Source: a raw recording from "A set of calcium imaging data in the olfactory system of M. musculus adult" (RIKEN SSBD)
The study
In vivo two-photon GCaMP imaging at several stages of the adult mouse olfactory system, comparing activity under different nasal airflow (natural breathing, artificial sniffing, continuous flow) and during odors at several dilutions.

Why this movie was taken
It is one recording of many, not chosen for what it shows, and may be uneventful. It is a periodic-airflow trial (one artificial sniff per 0.6 s, inferred) with valeraldehyde 1:10000 (inferred from the file label); a continuous-airflow counterpart exists. The cells are mitral/tufted cells in the olfactory bulb, probably dendrites in glomeruli (inferred). GCaMP variant and genotype are not given. Both panels show the same 509 x 24 µm strip. Top, gray: fluorescence. Bottom: dF/F against the 41-46 s mean; black no change, red +30%, yellow +80%, white +150% or more, blue -25%, cyan -50%. There are 188 frames, 0.106 s apart (each the mean of 3 scans), covering 41.0-60.8 s of a 315 s recording. Stimulus times were not recorded; the first of six odor presentations is inferred to start at about 48 s, duration unknown. No motion or bleaching correction, so movement or drift can mimic dF/F changes.

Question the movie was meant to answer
Does fluorescence in the strip change with the odor or with the sniff rhythm, and if so where, when and in which direction?

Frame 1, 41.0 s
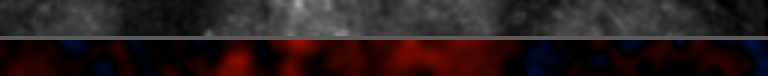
Mitral and tufted cells are the output neurons of the olfactory bulb. In each glomerulus, their apical dendritic tufts receive glutamate from sensory axons that share one odorant receptor, while periglomerular and short-axon cells adjust or suppress that drive. Calcium enters the dendrites through synaptic receptors and voltage-gated channels, and GCaMP reports it with a lag, so brief events are smoothed. In other work, sensory neurons also respond to the mechanical force of airflow, so sniffing alone can pace the bulb even without odor [PMC7378796]. Here an artificial sniff about every 0.6 s should deliver that rhythm, and dilute valeraldehyde, inferred to arrive near 48 s, will test which glomeruli are excited or inhibited on top of it.

At this pre-odor moment the tissue is at rest but not silent. Broad patches of labelled neuropil, probably neighbouring glomeruli, are separated by dimmer gaps that may be periglomerular borders, vessels or weakly labelled glomeruli. The patch on the near side of the dim gap sits about 10% above its 41–46 s mean, and a few spots in and beside the brightest central patch reach nearly 20%. The large patch beyond the gap and the patch at the opposite end are close to their means. The rises could be sniff-evoked or spontaneous calcium; slow drift or tissue movement could also produce them, and one frame cannot separate these.

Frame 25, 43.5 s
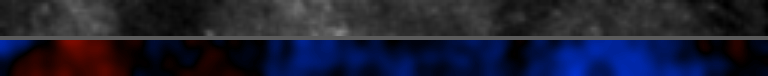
The glomerular tufts are cycling through calcium rises and falls before any odor is expected, and neighbouring glomeruli do so with different timing. Tufts in the large patch beyond the dim gap crest at 41.4, 42.1, 42.6–42.7 and 43.2 s, roughly 10–15% above their mean, with troughs of similar depth between and now. The spacing is close to 0.6 s, as expected if each artificial sniff drives a volley of sensory glutamate. The patch at the opposite end crests in the intervals, at 41.7, 42.3, 42.9 and now, half a cycle away. Its outer edge, across a sharp border, keeps time with the large patch instead.

The brightest central tufts follow less regular timing: they peak near 17% at 41.4 s, fall about 10% below their mean around 42.1–42.3 s, return briefly at 42.9 s and are low again. They are probably adding spontaneous activity or a different input. Differing sensory latency and local inhibition could set these phases. A below-mean value may simply be the trough between sniffs, not active suppression. Fine structures hold their positions, so sideways movement is an unlikely cause; small depth shifts remain possible.

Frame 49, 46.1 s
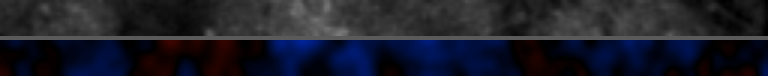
Before the expected odor, the glomeruli keep cycling at the sniff rate, and each large patch rises and falls as a unit. Tufts beyond the dim gap crest at 43.9, 44.4, 45.0 and 45.7 s, the largest about 20% above their mean, fall 5–15% below it between crests, and are slightly below it now. The rises fill the patch and stop sharply at its borders, as expected if many dendrites share input within one glomerulus. The near-side neighbour follows a few hundredths of a second later.

The opposite patch crests at 44.1, 44.7, 45.3 and 45.9 s, almost strictly opposed to the large patch. The central tufts do not keep this beat: they stay raised from 44.1 to 44.5 s, sink to about 15% below their mean by 45.2 s, rise briefly at 45.6 s and sink again at 46.0 s. Slow spontaneous activity probably dominates there.

With 0.6 s crests in most cycles, sniff-paced drive is well supported. The dendrites stay in place, and one depth movement would have to raise some patches, lower others and leave the central tufts unpaced.

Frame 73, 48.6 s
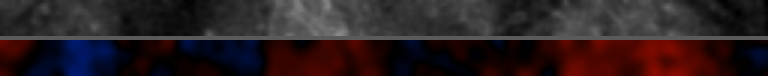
The glomeruli keep cycling through the inferred odor onset near 48 s without a clear added response. Tufts beyond the dim gap crest at 46.2, 46.8, 47.4, 48.0 and now, about 10–15% above their mean and no more than before. The opposite patch crests between them, at 46.5, 47.1, 47.7 and 48.3 s, which supports different response phases and argues against uniform brightening from movement. The near-side neighbour has its largest ordinary cycle, near 18%, at 47.5–47.6 s.

The longest event is in the central tufts, which stay 10–15% above their mean from 46.4 to 47.0 s, with one small spot near 30% at 46.8–46.9 s, then fall to 10–14% below by 47.4–47.7 s. The spot is probably a few dendrites with an extra spontaneous calcium influx, since this rise outlasts one sniff.

About thirteen crests since 41 s are spaced at 0.6 s, so the rhythm is secure in the other patches. In the continuous-airflow recording of this field it is absent, so it depends on pulsed air and not on the animal's own breathing. Odor delivery may lag, so a later response remains possible.

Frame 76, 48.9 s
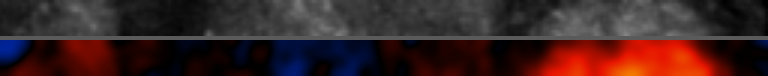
The glomerulus beyond the dim gap now gives its strongest rise so far, the first good candidate for an odor response. Its tufts fell from about 10% above their mean at 48.6 s to 8% below it by 48.8 s, then jumped within about 0.1 s to 30% above across the patch, with the brightest dendrites near 50%. That exceeds the largest pre-odor crest of about 20%, and it comes when the sniff rhythm should be near its trough, half a cycle after the 48.6 s crest. The rise fills the patch and fades at its borders, as expected if many mitral/tufted dendrites receive one synchronous volley of sensory glutamate. Valeraldehyde probably provided this extra input, but one peak and an inferred onset cannot prove it.

The central tufts reached about 15% at 48.7 s and are now slightly below their mean, while the opposite patch has climbed to about 10% above its own, its usual crest. The near-side neighbour is still near its mean. The outer edge is below its mean, as usual when the opposite patch is up.

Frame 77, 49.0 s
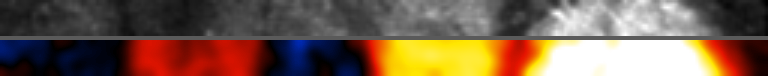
Valeraldehyde has probably now reached the epithelium, because several glomeruli are recruited far beyond their pre-odor cycling. The glomerulus beyond the dim gap, which began rising at 48.9 s, has climbed within about 0.1 s to 150% or more above its mean. The patch on the near side of that gap was near its mean a moment ago and is now at roughly 85%, while a dim, weakly labelled patch on the far side of the central tufts reaches about 20–25%. This graded, staggered recruitment fits sensory inputs with different affinities and latencies, perhaps carried on one odor volley.

The central tufts stay slightly below their mean beside this strong activation, and the patch at the opposite end has dropped back to just below its own. Lateral inhibition could hold them down, but these values match ordinary troughs.

Movement is unlikely as the main cause, since fine dendrites brighten in place and the rises stop at patch borders. The partial rise within the gap may be light spilling over from its neighbours.

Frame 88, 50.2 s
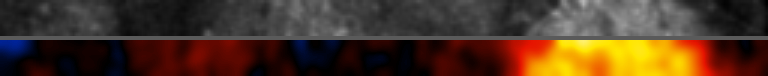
The odor-driven activity peaks and then subsides at a different pace in each glomerulus, while other dendrites are pushed below their means. The two weaker responders peak near 90% and 130% at 49.3 s, fall to about 25–35% by 49.6–49.7 s, rebound to about 40–50% at 49.9 s and are now within 10% of baseline. The glomerulus beyond the dim gap stays above 150% until 50.0 s, with its raw fluorescence dipping at 49.5–49.6 s and recovering by 49.8 s, and is still near 70%. A second volley about 0.6 s after the first would explain the shared rebound. It need not be a second sniff, because the same rebound occurs in this field under continuous airflow; pulsed odor delivery or circuit dynamics are alternatives. Stronger receptor drive probably sustains the large response.

The opposite patch falls about 13% below its mean at 49.3 s and again at 49.8 s, and its crest expected at 49.5 s barely reaches the mean. Its outer edge loses its rhythm and stays 5–12% below its mean throughout. The opposite patch dips similarly in the continuous-airflow trial, so odor probably suppresses it. In other work such suppression usually accompanies reduced glutamate input, with little sign of lateral inhibition [PMC8059884]. The central tufts show no comparable change.

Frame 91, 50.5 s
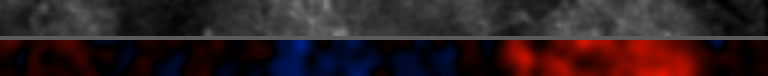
The strongly driven glomerulus is now recovering, as calcium influx into its mitral/tufted dendrites falls behind clearance. Its tufts decline from about 70% above their mean to 44%, 28% and 16% in successive steps, a smooth fall with a time constant near 0.2 s. No new rise interrupts this, although a third volley might be expected around 50.4–50.5 s if the two earlier ones set a rhythm. Odor drive has probably weakened, through odor clearing, receptor adaptation, terminal depression or presynaptic inhibition; a smaller volley hidden in the decay remains possible. Recovery is slightly uneven: some dendrites are nearer to baseline than others in the patch.

This fall also shows how fast the indicator can dim here, and the quick drops in ordinary sniff cycles are no faster. Those drops therefore do not require tissue movement.

The two weaker responders have drifted to roughly their means, and central tufts lie only about 5% below theirs. The opposite patch dips about 7% and returns. Its outer edge rises from below its mean to about 5% above it, so the suppression seen there during the odor has ended and ordinary cycling is back.

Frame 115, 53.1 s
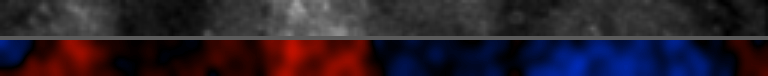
The strongly driven glomerulus settles below its earlier level, but its sniff rhythm soon shows again on the lowered baseline. Its tufts are near their mean until about 51.1 s, with a small raised spot left at the gap-side edge. From 51.3 to 52.6 s they average about 11% below it, with troughs of 15–18% and weak crests at 51.7 and 52.2 s that stay about 5% below the mean. By 52.8–52.9 s they crest about 7% above their mean, before falling to 11% below now. The undershoot is thus a lowered, damped cycle lasting about 1.5 s. Receptor adaptation, depression of sensory terminals, lingering inhibition or a post-burst hyperpolarization could each cause it, but an equally strong response under continuous airflow leaves no such undershoot, so strong activation alone is not a sufficient explanation. The near-side neighbour dips less, and crests near 14% at 52.9 s.

Elsewhere the opposite patch keeps its 0.6 s rhythm, with a tall crest near 15% at 52.5 s, and its outer edge crests at 10–13% at 51.0 and 51.6 s, perhaps a mild rebound after suppression. Central tufts fluctuate irregularly between about 13% below and 18% above, reaching their highest at 53.0 s, so any suppression of them was not lasting.

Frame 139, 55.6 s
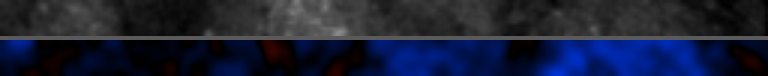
The strongly driven glomerulus keeps cycling at the sniff rate, now around a slightly lower level. Its mitral/tufted tufts crest at 53.4–53.5 s about 6% above their mean, at 54.0 and 54.6 s just below it and at 55.2 s just above it. Troughs between crests reach 15–19% below, as now. The crests are clearly smaller than the pre-odor 10–20%, while the troughs are as deep or deeper, so the whole rhythm sits about 6% lower. Residual receptor adaptation, terminal depression or inhibition could do this; slow fluorescence drift could too.

Its near-side neighbour crests at nearly the same moments or a few hundredths of a second later, reaching 10% at 55.2 s, so the two probably share sniff timing with a small latency difference. The opposite patch crests in the gaps, at 53.7, 54.2, 54.9 and 55.5 s, while its outer edge keeps time with the strong glomerulus and reaches 12% at 53.9 s. Central tufts lose their 53.0–53.1 s rise within 0.4 s and sit about 12% below their mean from 54.1 to 54.4 s, again without a sniff-locked pattern. No new odor-sized response appears.

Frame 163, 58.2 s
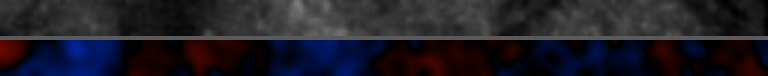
The mitral/tufted dendrites remain in low-amplitude, sniff-rate cycling, with no second odor-sized response. The strongly driven glomerulus crests at 55.7, 56.5, 57.0 and 57.6 s, never more than about 8% above its mean, and falls 15–19% below it between. The near-side neighbour follows each crest, often about 0.1 s later, as at 57.7 s, which fits a slightly longer latency. Central tufts rise about 6% at 56.5 and 57.7 s and are otherwise irregular. The weakly labelled far responder brightens about 9% at 56.2 s and returns within 0.3 s, far below its odor response.

The opposite patch crests at 56.0, 56.7, 57.3 and 57.8 s, when the strong glomerulus is low, and its outer edge changes in the opposite direction across a sharp border. A border between two glomeruli with opposed sniff phases would look like this; in other work, output neurons also diverge in their sniff-locking [PMC7378796]. Breathing-linked depth movement could add to it, but the fine texture changes little. It would also have to spare the central tufts and give the far responder a phase midway between the opposed patches. Small movement cannot be excluded, yet neural phase differences explain more.

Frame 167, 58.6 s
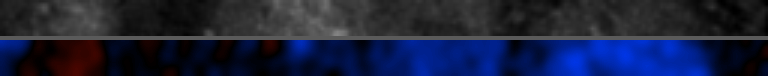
Two of the glomeruli that responded to odor swing together into the low phase of their cycle, this time seen moment by moment. After a slight rise at 58.3 s, the strongly driven glomerulus falls to about 15% below its mean at 58.5 s and 18% below now. Its near-side neighbour drops with it, from about 5% above to 12% below, and the central tufts dip about 10% and begin to return. A fall lasting 0.2–0.3 s fits half of a 0.6 s sniff, when sensory drive would wane and calcium would be cleared.

The opposite patch does the reverse, rising from about 9% below its mean to 9% above at 58.5 s, while its outer edge falls across the same sharp border. This opposition has held since before the odor, as expected of neighbouring glomeruli driven at opposed sniff phases. In other work, inhaling clean air can excite some output cells and suppress others [PMC6597857]. A small depth shift paced by the air pulses remains possible, but the dendrites stay in place. Active inhibition cannot be inferred from this trough alone.

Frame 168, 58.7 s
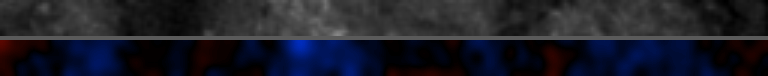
The glomeruli are leaving the shared low phase, and the opposed patches cross over within about 0.1 s. Tufts in the strongly driven glomerulus recover from 18% below their mean to about 4% below, and the near-side neighbour climbs from 12% below to its mean. A new sniff-driven volley of sensory glutamate could start such a rise, and it is no larger than the ordinary cycle.

The opposite patch drops from about 4% above its mean to 5% below, already past its crest, while its outer edge swings from 7% below to 4% above. This loss is no quicker than calcium signals have fallen elsewhere in this recording after strong activation, so clearance can account for it and movement is not required. The central tufts do not join the recovery and deepen slightly, so the tissue is not brightening uniformly. Their independence fits local calcium timing better than one movement of the whole field.

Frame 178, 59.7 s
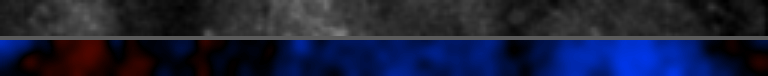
The two glomeruli flanking the dim gap run through nearly two full cycles, at the pace of the artificial sniff. Tufts in the strongly driven glomerulus crest about 7% above their mean at 58.8 s, fall to 15% below at 59.1–59.2 s, crest again near 7% at 59.4 s, and are about 18% below now. With the slight rise at 58.3 s, the crests are 0.5–0.6 s apart. The near-side neighbour keeps almost the same timing with shallower troughs and crests up to 12%.

The central tufts rise about 9% at 58.9 s but miss the 59.4 s crest, so local calcium drive differs there. The weakly labelled far responder brightens slightly at 59.2 s, between the strong glomerulus's crests, as its offset phase would predict. The opposite patch crests at 59.1 and 59.6 s, while its outer edge does the reverse.

Sniff-paced glutamate input can drive these cycles, and the last fall, about 25 points in 0.3 s, is within the pace at which the odor response decayed. Small rhythmic depth movement cannot be excluded, and nothing here approaches the odor response.

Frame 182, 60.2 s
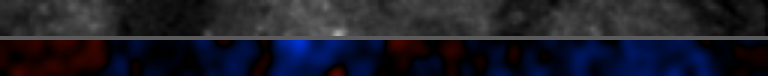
The two glomeruli flanking the dim gap complete another low-amplitude cycle, about 0.6 s after their 59.4 s crest, in step with the artificial sniff. Tufts in the strongly driven glomerulus recover from 18% below their mean to about 4% above at 60.0 s, then slip back to 6% below. Its near-side neighbour rises more, to about 11–12%, stays up at 60.1 s and is at its mean now. The weaker odor responder thus has the larger, slightly later rise here, the reverse of the pre-odor balance, perhaps because residual adaptation or inhibition still limits the strong one, though slow drift could do the same.

Central tufts do not join: they lie about 8% below their mean, and nearly 20% below in one area, so their drive is independent of this beat. The opposite patch falls as the flanking pair rises and is rising again now. Its outer edge opposes it until 60.1 s and is still slightly raised, so the two overlap briefly at the turn of the cycle. No second odor-sized response appears.

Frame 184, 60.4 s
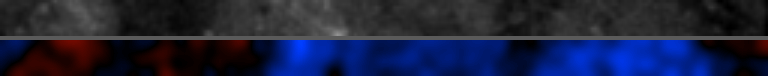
The glomeruli return to the low phase of their shared cycle, about 0.6 s after the 59.7 s trough, again in step with the artificial sniff. Tufts in the strongly driven glomerulus sink from 6% below their mean to 15% below at 60.3 s and 17% below now. Their near-side neighbour falls from about its mean to 11% below, and the central tufts, already low, reach about 15% below, with one spot near 25%. Waning sensory glutamate and calcium clearance could produce this fall.

The opposite patch rises to about 14% above its mean at 60.3 s, among its tallest crests, then eases to 5%, while its outer edge swings from slightly above its mean to 5% below. The opposed timing therefore persists cycle after cycle, which suits fixed sniff phases in neighbouring glomeruli. Because this trough repeats with every sniff, it is not evidence for active inhibition, and a small airflow-paced depth shift could still contribute.

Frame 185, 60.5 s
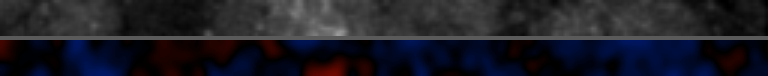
The glomeruli leave their shared low phase within about 0.1 s, three 0.6 s cycles after the similar turn at 58.7 s, so the tissue still keeps the artificial sniff's pace. The central tufts, which deepened at that earlier turn, now recover most: they climb from about 14% below their mean to it, and a small group of dendrites at the patch margin reaches about 14% above. Their different behaviour at the same sniff phase again shows that they are not locked to this beat. The strongly driven glomerulus and its near-side neighbour both recover to about 4% below their means.

A fresh volley of sensory glutamate could drive the shared rise, with extra calcium influx in those few central dendrites. The opposite patch drops from 5% above its mean to 4% below and its outer edge turns slightly positive, the usual opposed crossing. A small depth shift could also alter the central dendrites, and the local rise is far too small to be read as an odor response.

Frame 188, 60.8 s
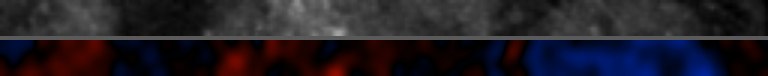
The glomeruli complete one more sniff-paced cycle, cresting about 0.6 s after the 60.0 s rise. Central tufts and the near-side neighbour climb to about 10% above their means at 60.6 s, while the strongly driven glomerulus reaches only about 4% and slips toward its mean. The neighbour crests later, near 13% at 60.7 s, repeating its larger, slightly later rise of the previous cycle. Weaker residual adaptation or inhibition there remains a guess.

By 60.8 s the neighbour is near its mean and the strong glomerulus about 8% below, while the opposite patch rises to roughly 6% and its outer edge falls. The few raised central dendrites stay 15–20% up throughout, so local calcium entry there is plausible.

Overall, only the 49–50 s rise stands out as a probable excitatory odor response. The small cycles follow the sniff rate to the end, each patch at its own phase, which favours sniff-driven calcium over tissue movement without excluding a small movement contribution.

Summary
Mitral and tufted cells carry the olfactory bulb's output. Their dendritic tufts receive sensory glutamate within glomeruli, and local interneurons adjust that drive. From 41.0 to 48.8 s, most putative glomeruli cycled every 0.6 s, mostly within 10–20% of their means, each at its own phase; the central tufts fluctuated irregularly. At 48.9 s the glomerulus beyond the dim gap jumped to 30% above its mean, out of step with that rhythm, and at 49.0 s it reached 150% or more, the display's limit. Two other patches followed, peaking near 90% and 130% at 49.3 s. The opposite patch and its outer edge instead dipped below their means. Valeraldehyde probably drove this selective recruitment.

The weaker responders fell to 25–35% by 49.7 s, rebounded to 40–50% at 49.9 s and then recovered. The strong one stayed above 150% until 50.0 s, fell to about 16% by 50.5 s, and averaged 11% below its mean from 51.3 to 52.6 s, its sniff cycle soon visible throughout. Cycling then continued to the end, about 5% lower in that glomerulus.

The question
Yes for both, with limits. For odor, fluorescence rises from 48.9 to about 50.5 s in the glomerulus beyond the dim gap and, more weakly and briefly, in two patches on its near side. It falls by up to about 13% in the opposite patch, and its outer edge stays below its mean from 49.0 to 50.2 s. The same three patches rise and the opposite patch dips at the same time in the continuous-airflow trial of this field, which supports a real odor response, though onset is inferred.

For sniffing, the strong glomerulus, its near-side neighbour, the opposite patch and the outer edge go up and down every 0.6 s before and after odor. This rhythm is absent under continuous airflow, so it follows the air pulses. Fixed phases in each patch, one intermediate phase, an unpaced central patch, dendrites that hold their positions and only slight texture changes favour calcium over movement, though small airflow-linked depth shifts are not excluded.

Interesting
1. Unequal responses with a shared rebound. The strongest glomerulus led by about 0.1 s here, but its neighbour rose with it under continuous airflow, so the lead is not a fixed property. A second peak about 0.6 s after the first occurs in both trials, so it need not be a second sniff; pulsed odor or circuit dynamics are alternatives. Recorded odor concentration and sensory-terminal imaging would test this; clipping at 150% hides the true peak.

2. Suppression and undershoot. The opposite patch dipped during odor in both trials, so odor-linked suppression is moderately likely. In other work, such suppression mostly follows reduced glutamate input [PMC8059884]. The strong glomerulus's undershoot is absent under continuous airflow, so confidence in it is low. The remaining presentations, blank trials, glutamate imaging and GABA-receptor block would help.

3. Opposed sniff phases. The opposite patch crests about half a cycle from the strong glomerulus, the far responder leads the strong one by about 0.16 s, and the near-side neighbour lags by about 0.04 s. Differing sensory latency or inhibition could set these. Recorded airflow, a static second fluorophore and volumetric imaging would exclude movement.

